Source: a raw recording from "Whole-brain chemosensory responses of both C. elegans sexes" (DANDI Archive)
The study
Adult C. elegans hermaphrodites and males (NeuroPAL strain with GCaMP6s in all neuronal nuclei) were held in a U-shaped microfluidic trap, with head and tail in one field. Food, pheromone, odour, salt, osmotic and toxic cues were flowed past the nose in random order, each for 15 s followed by 45 s of buffer. The collection was made to compare chemosensory responses across the brain between the sexes.

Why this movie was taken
It is a flow-switch control in one adult hermaphrodite (20220427_h7). Plain buffer is delivered from 15.0 to 30.1 s, its first presentation in the recording, with buffer before and after. Left panel: whole field, head on the right (nose up), tail on the left, mid-body out of view; green is GCaMP6s (brighter means more calcium), magenta a calcium-insensitive red marker of neuronal nuclei. Small specks along the body can be gut autofluorescence. Right panel: the same head enlarged 2x, GCaMP6s alone in gray. The clip runs 0 to 59.77 s, 160 frames about 0.38 s apart; left-panel pixels are 0.4 µm. Each frame is a maximum projection of 23 smoothed planes, so depth is lost and nuclei can overlap. Contrast is fixed; motion and bleaching are uncorrected.

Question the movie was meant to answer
Does neuronal calcium in the head or tail change when the flow is switched between buffer streams, and if so, when and where?

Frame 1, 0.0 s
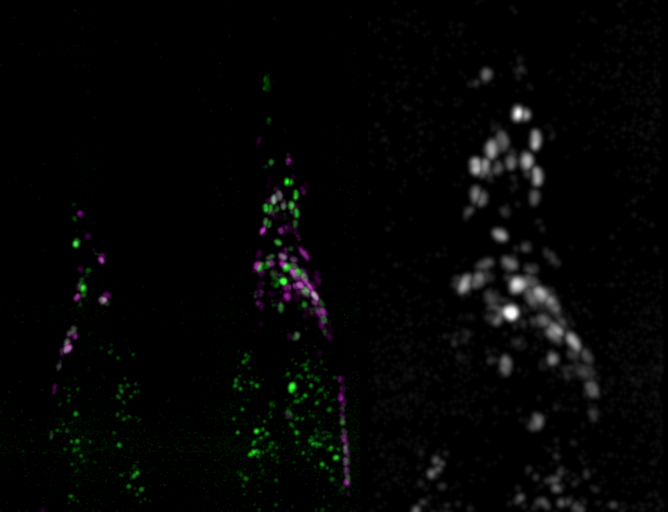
The nervous system of this adult hermaphrodite has 302 neurons, most of them packed into ganglia around the pharynx and nerve ring, with a smaller set in the tail. Amphid sensory neurons sample the fluid at the nose through ciliated dendrites and pass signals to interneurons and motor neurons in the ring; phasmid neurons sense chemicals at the tail. Depolarization opens voltage-gated calcium channels, and nuclear GCaMP6s reports a smoothed, delayed version of that calcium.

Switching one buffer for another offers no new chemical, so any locked response should reflect flow, pressure or touch, or traces left in the lines. Spontaneous activity must be told apart from it.

The worm is now in buffer, 15 s before the switch. Nuclei of the anterior ganglion form a cluster behind the nose, and a denser group lies behind the probable nerve-ring gap. From there a chain tapers along one side, probably the ventral and retrovesicular ganglia leading into the ventral cord. GCaMP6s is uneven: two nuclei in the posterior head group and one of an anterior pair are brightest, as is one near the tail tip. A single frame cannot separate high calcium from high expression. The specks in the mid-body are probably gut granules.

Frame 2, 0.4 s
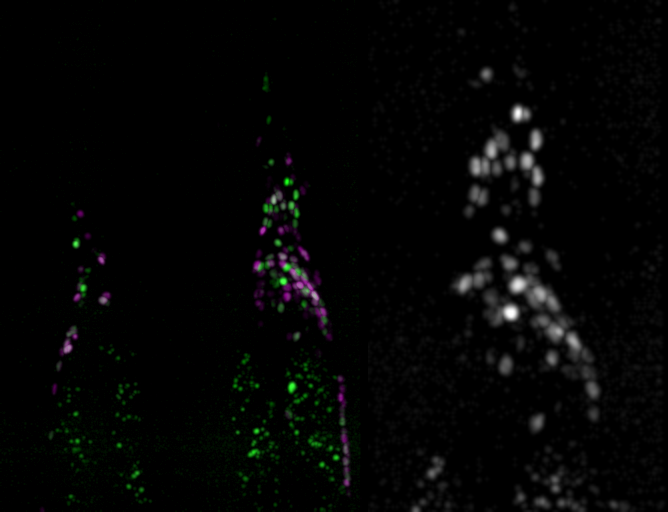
The head and tail neurons hold a steady calcium level across this first step in buffer. The two brightest nuclei behind the nerve ring, the bright one of the anterior pair and the one near the tail tip all keep their GCaMP6s level, and the ventral chain keeps its order of bright and dim cells. Only faint, overlapping nuclei in the posterior head group look slightly different, no more than flicker or small depth shifts would produce. The nuclei also stay in place relative to one another, so the body wall muscles and pharynx are not deforming the head ganglia noticeably.

This interval is a weak test of quiet. In other work, nuclear GCaMP6s takes around a second or more to rise and several to decay, so a neuron that had just depolarized might not show it yet. The pair gives a first estimate of frame-to-frame noise, against which later changes can be judged.

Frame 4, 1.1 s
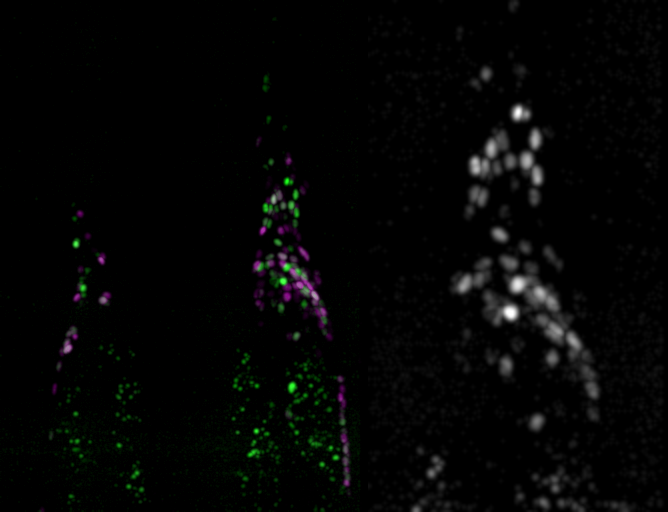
The neurons of the head and tail stay near their resting calcium level, still well before the switch. The two brightest nuclei behind the nerve ring, the brighter cell of the anterior pair and the bright tail neuron hold their GCaMP6s level throughout, and no neighbour climbs toward them. With just over a second now covered, a strong, fast depolarization near the start should have begun to show in a nucleus, so the case for quiet is slightly better than before, though slow or weak changes remain untested.

What does vary is the outline of faint, crowded nuclei: one on the ventral-chain side of the ring looks more elongated, and dim cells beside the brightest posterior nucleus separate a little differently. Slight tissue movement, perhaps from the pharynx or head muscles, could change their overlap in projection, and this explains it better than calcium rises in several cells.

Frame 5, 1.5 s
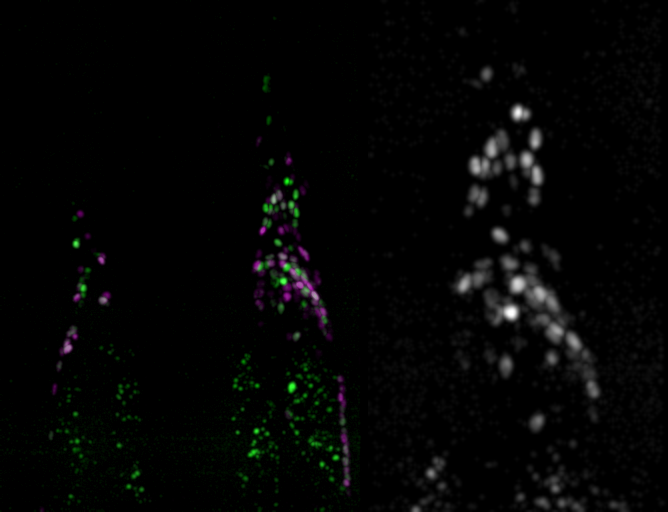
The head and tail neurons remain at a steady calcium level in buffer, with no depolarization visible in any nucleus that can be followed. The brightest posterior nucleus, the brighter cell of the anterior pair and the bright tail neuron hold their GCaMP6s level, while the second bright nucleus behind the ring is at most marginally dimmer, within the flicker seen so far.

Faint cells vary again: the last nucleus of the ventral chain looks weaker, and the dim group beside the brightest posterior nucleus changes outline. The elongated nucleus noted near the ring at 1.1 s has altered its shape again, which favors noise and shifting overlap in projection over a sustained calcium rise. A calcium drop in the ventral-chain cell is possible, but indicator decay usually takes longer than one 0.4 s step, so it would have to continue in later frames to count.

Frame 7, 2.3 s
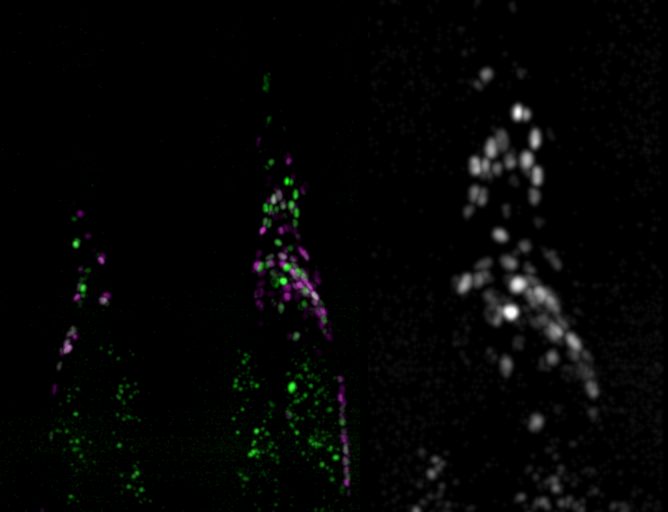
The head and tail neurons stay at a near-steady calcium level in buffer, about 13 s before the switch. The brightest nucleus behind the nerve ring, the brighter cell of the anterior pair and the bright tail neuron all hold their GCaMP6s level. The second bright nucleus behind the ring, marginally dim at 1.5 s, is slightly brighter by 2.3 s. A small spontaneous calcium rise is possible, but a recovery within flicker is just as likely. A real rise should persist or grow over the next second or two, given how slowly the nuclear indicator decays.

The end of the ventral chain shows no continuing fall, so the weaker signal there at 1.5 s was probably noise or overlap rather than a calcium drop. A very faint nucleus becomes visible in the nerve-ring gap at 2.3 s while its neighbours stay put; it sits near the detection limit, so one appearance does not establish activity.

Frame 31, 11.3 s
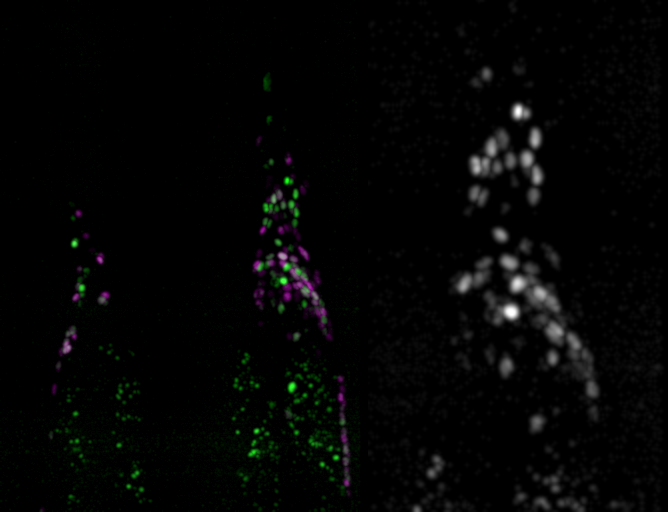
The head network is changing state: between about 8 and 10 s, some five seconds before the switch, one set of neurons begins to gain calcium while another loses it. The nucleus just ahead of the two brightest cells climbs from about 9.5 s and has gained roughly half by 11.3 s, followed by its neighbour on the ventral-chain side. Over the same seconds the rearmost nucleus of the anterior ganglion, on the side away from the chain, loses most of its GCaMP6s, and a cell midway along the chain falls by about a third. A cell beside the chain brightens near 7 to 8 s and then fades. One tail nucleus, probably lumbar, starts to fall too.

In other restrained worms, AVA command neurons and RME motor neurons hold long, opposing states only weakly tied to stimulus onset (PMC13661047). These cells are not identified, but a spontaneous transition of that kind is the likeliest reading. The red marker changes in the same nuclei, in the same direction and often by more, so it is not acting as a calcium-insensitive reference here. Shared movement explains this poorly, because close neighbours change in opposite directions while the posterior head group shifts only about 0.1 µm.

The second bright cell, the anterior pair and the bright tail neuron stay within flicker, which argues against general bleaching.

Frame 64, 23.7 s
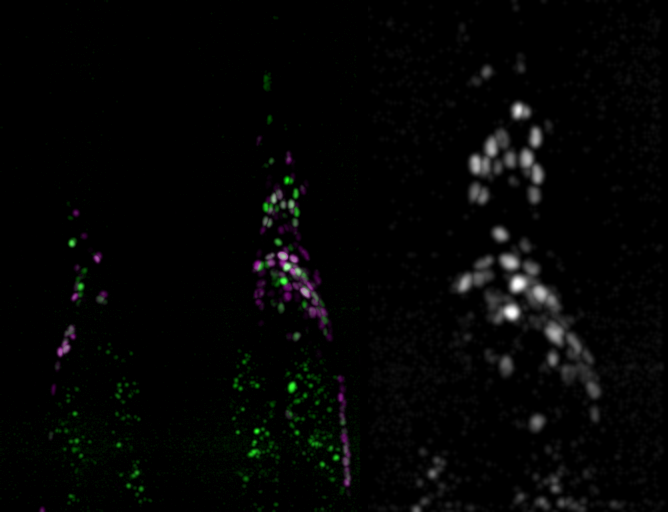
The state change that began near 9 s spreads and settles across the flow switch at 15.0 s rather than starting there. The nucleus just ahead of the two brightest cells reaches more than twice its starting GCaMP6s by about 16 s and holds it, and its neighbour on the ventral-chain side reaches about 2.4 times. The second bright cell, steady until about 12 s, gains about a fifth by 19 s. Meanwhile the elongated nucleus on the ventral-chain side and the faint ring-gap nucleus lose about 70%, and the rearmost anterior nucleus fades out. They do so in place, so falling calcium is more likely than movement.

A second wave follows. Several anterior-ganglion nuclei reach a minimum at about 11 to 14 s, turn upward, and are still rising at 23.7 s, most clearly in the red marker, which keeps following the same time courses as GCaMP6s. In the preanal ganglion, one neuron begins to rise at about 15 s, roughly triples its GCaMP6s and peaks near 22 s.

The preanal onset coincides with the switch and could be a flow response, but one presentation cannot show that. The anterior nuclei turned a second or more earlier, and no unusual number of head neurons change course at 15 s, so a cascade already running is the simpler explanation. The bright tail-tip neuron holds steady.

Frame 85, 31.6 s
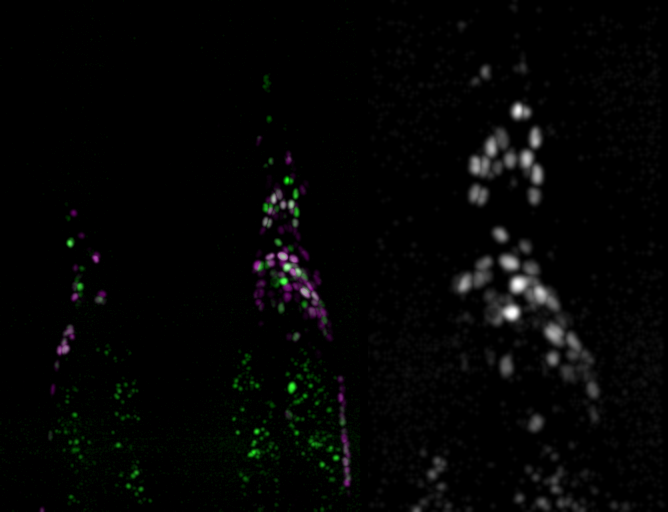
The head network holds its new state through the end of the buffer pulse while single neurons keep changing. The nucleus just ahead of the two brightest cells and its neighbour remain at about 2.2 times their starting GCaMP6s, and the second bright cell stays about a fifth above its start. A nucleus across the head group from the ventral chain, already rising at 23.7 s, reaches nearly twice its starting level by 29 to 31 s. A dim cell beside the brightest nucleus peaks near 27 s, and a second preanal neuron, low until about 22 s, doubles its red-marker signal by 28 s with a smaller GCaMP6s rise.

No calcium change clearly begins at 30.1 s. One neuron midway along the ventral chain is climbing steeply at 31.6 s, but it had started near 28 s. Several anterior-ganglion nuclei end their climb close to 30 s; this may be chance, since no unusual number of head neurons change course at the return. With only 1.5 s elapsed, a slow off-response could still emerge.

The tail moves: its tip drifts sideways by about half a micrometre and the preanal ganglion by less, and near 31.2 s a brief twitch of similar size displaces several tail nuclei for a frame or two. That is movement, perhaps muscle tone or flow, and it makes tail brightness at that moment unreliable.

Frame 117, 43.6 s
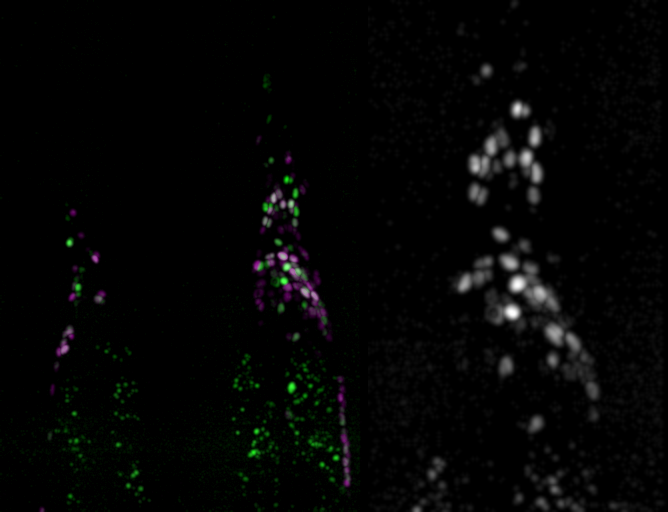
The head network stays in its second state while a few neurons fluctuate on top of it, none starting together at the earlier return of buffer. The nucleus just ahead of the two brightest cells slips only slightly, to about twice its starting GCaMP6s, and its neighbour keeps a similar level. The neuron midway along the ventral chain makes a calcium transient that peaks near 32.7 s, falls back by about 37 s, and is rising to a second peak at 43.6 s. The nucleus across the head group stays high until about 35 s, drops, and rebounds briefly near 42 s. The dim cell beside the brightest nucleus decays to its early level.

The repeated chain transient shows that this cell fluctuates without a new switch, so its first rise is better read as spontaneous than as an off-response. Such transients riding on a lasting state would fit neurons tied to head bending or local motor rhythm, but the cells are unidentified.

In the tail, the first preanal neuron to rise keeps declining, and the probable lumbar nucleus that fell before the pulse slowly recovers. A ventral-cord nucleus pulses about every 7 to 8 s, here near 34 and 41 s, but only in the red marker. It did so before the pulse as well, so neither switch drives it.

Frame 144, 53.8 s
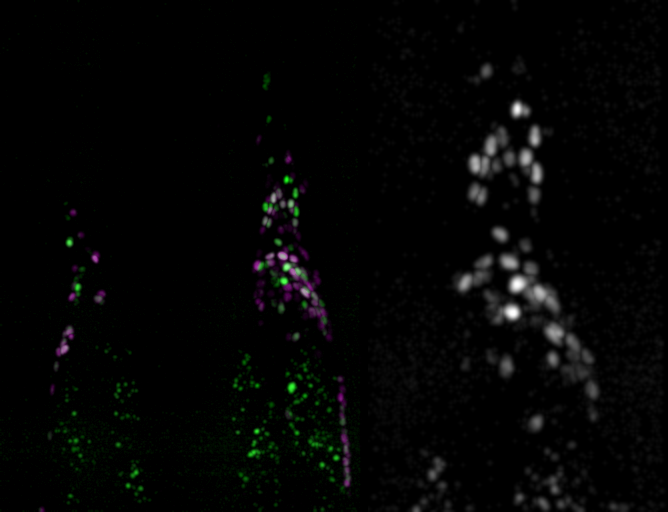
The head network keeps its second state 21 to 24 s after the return to the first buffer stream, and the neurons that fluctuate continue to do so on their own schedules. The neuron midway along the ventral chain completes its second transient: it peaks near 44 s and has lost about 30% of that GCaMP6s by 51.5 to 53.8 s, a slow fall typical of nuclear calcium and too consistent for flicker. The nucleus across the head group falls to a minimum near 47 s and then climbs back to about its earlier high by 53.8 s. In the anterior ganglion, two nuclei that rose in the second wave slip back, and another dips near 48 s and partly recovers, mainly in the red marker.

These changes go in different directions at different times, and none begins together with another in a way that points to a common trigger. They look like continuing spontaneous activity within one network state, although the cells cannot be named. General bleaching cannot produce the rises.

The nucleus just ahead of the two brightest cells drifts down a little, to just under twice its starting GCaMP6s, while the second bright cell and the bright tail neuron hold nearly the same level. Slow bleaching or relaxing calcium could each account for that drift.

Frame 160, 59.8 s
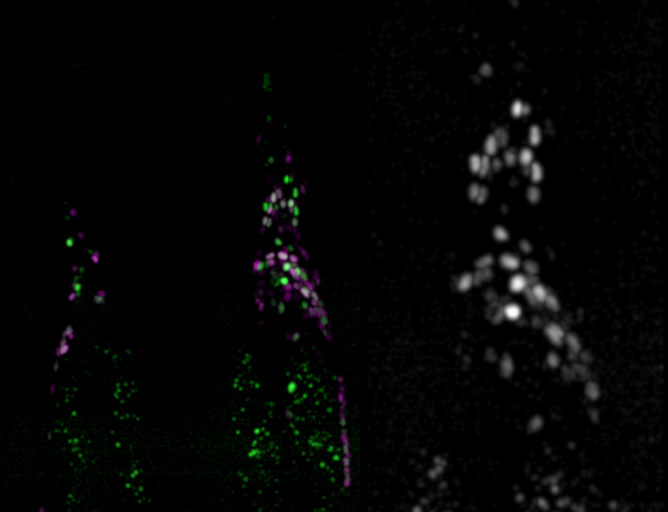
The head network ends the recording in a different calcium state from the one it began in, almost 30 s after the return to the first buffer stream. At 57.5 to 59.8 s the nucleus just ahead of the two brightest cells and its neighbour still carry about 1.8 times their starting GCaMP6s, and the second bright cell stays slightly raised. The elongated nucleus on the ventral-chain side and the ring-gap nucleus remain near a fifth of their start, the rearmost anterior nucleus stays dark, and the neuron midway along the chain is again low. The nucleus across the head group stays high. The bright tail-tip neuron is steady. The anterior pair is slightly dimmer, probably from bleaching or slow drift.

The switch into this state began at about 8 to 10 s, before the first flow change, and outlasted both flow changes, which argues against buffer delivery as its trigger. Single neurons then rose and fell at scattered times, as expected of spontaneous network activity. One preanal neuron began rising close to 15 s, so a weak local response to flow cannot be excluded.

A single presentation cannot separate a locked response from coincidence. Repeated presentations, neuron identities, and confirmation of which channel carries the calcium indicator are needed, because the red marker followed the same time courses as GCaMP6s.

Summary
In this adult hermaphrodite, the head network moved from one calcium state to another during a control that delivered only buffer. From about 8 to 10 s, a nucleus just ahead of the two brightest cells and its neighbour began rising to more than twice their starting GCaMP6s. The rearmost anterior nucleus, a ring-gap nucleus, the elongated nucleus on the ventral-chain side and several chain cells fell. A second wave, with anterior-ganglion nuclei turning upward at about 11 to 14 s and a preanal neuron at about 15 s, followed. Much of the new pattern lasted to the end, with single-cell transients on top. The red marker, described as calcium-insensitive, followed the same time courses (median correlation 0.94 in 31 changing head nuclei), usually by more, so it carries calcium signal, through bleed-through or exchanged labels. Tissue moved little: about 0.1 µm in the posterior head, 0.6 µm in the anterior ganglion, and about 2.5 µm at the tail tip.

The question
Partly answered. Calcium did change in head and tail, but the main change began about 5 to 7 s before the first switch. The number of head neurons changing course at 15.0 or 30.1 s was unremarkable for this movie, and no clear off-response appeared. One preanal neuron began rising at about 15 s, within a second of the switch; this could be coincidence or flow. A male buffer control also changed state at about 12 to 17 s, near its switch, and again at about 47 to 50 s, far from one. So flow may bias the timing of transitions, but spontaneous ones occur. Display saturation hides rises in the brightest nucleus, and this is one presentation in one worm.

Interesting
1. Neighbouring neurons moved in opposite directions and stayed apart for 45 s. In other work, AVA command neurons and RME motor neurons hold such opposing, long-lasting states (PMC13661047). I am fairly sure this is a network transition, and unsure whether it is a forward-to-reversal one. NeuroPAL identities would decide.

2. The red marker tracks calcium. In a salt recording from the same set, nuclei that brightened during the salt pulse did so in the red marker as well. I am confident of the shared signal, less so of its cause. A GCaMP6s-to-red ratio would therefore mislead; the raw channel assignment and a strain lacking GCaMP6s would settle it.

3. One neuron midway along the ventral chain peaked near 33 and 44 s, and a ventral-cord nucleus pulsed about every 7.5 s in the red marker alone. These may be local motor rhythms continuing in a held worm. Confidence is low for function; identities and longer recordings, with the muscle paralysed, would test it.

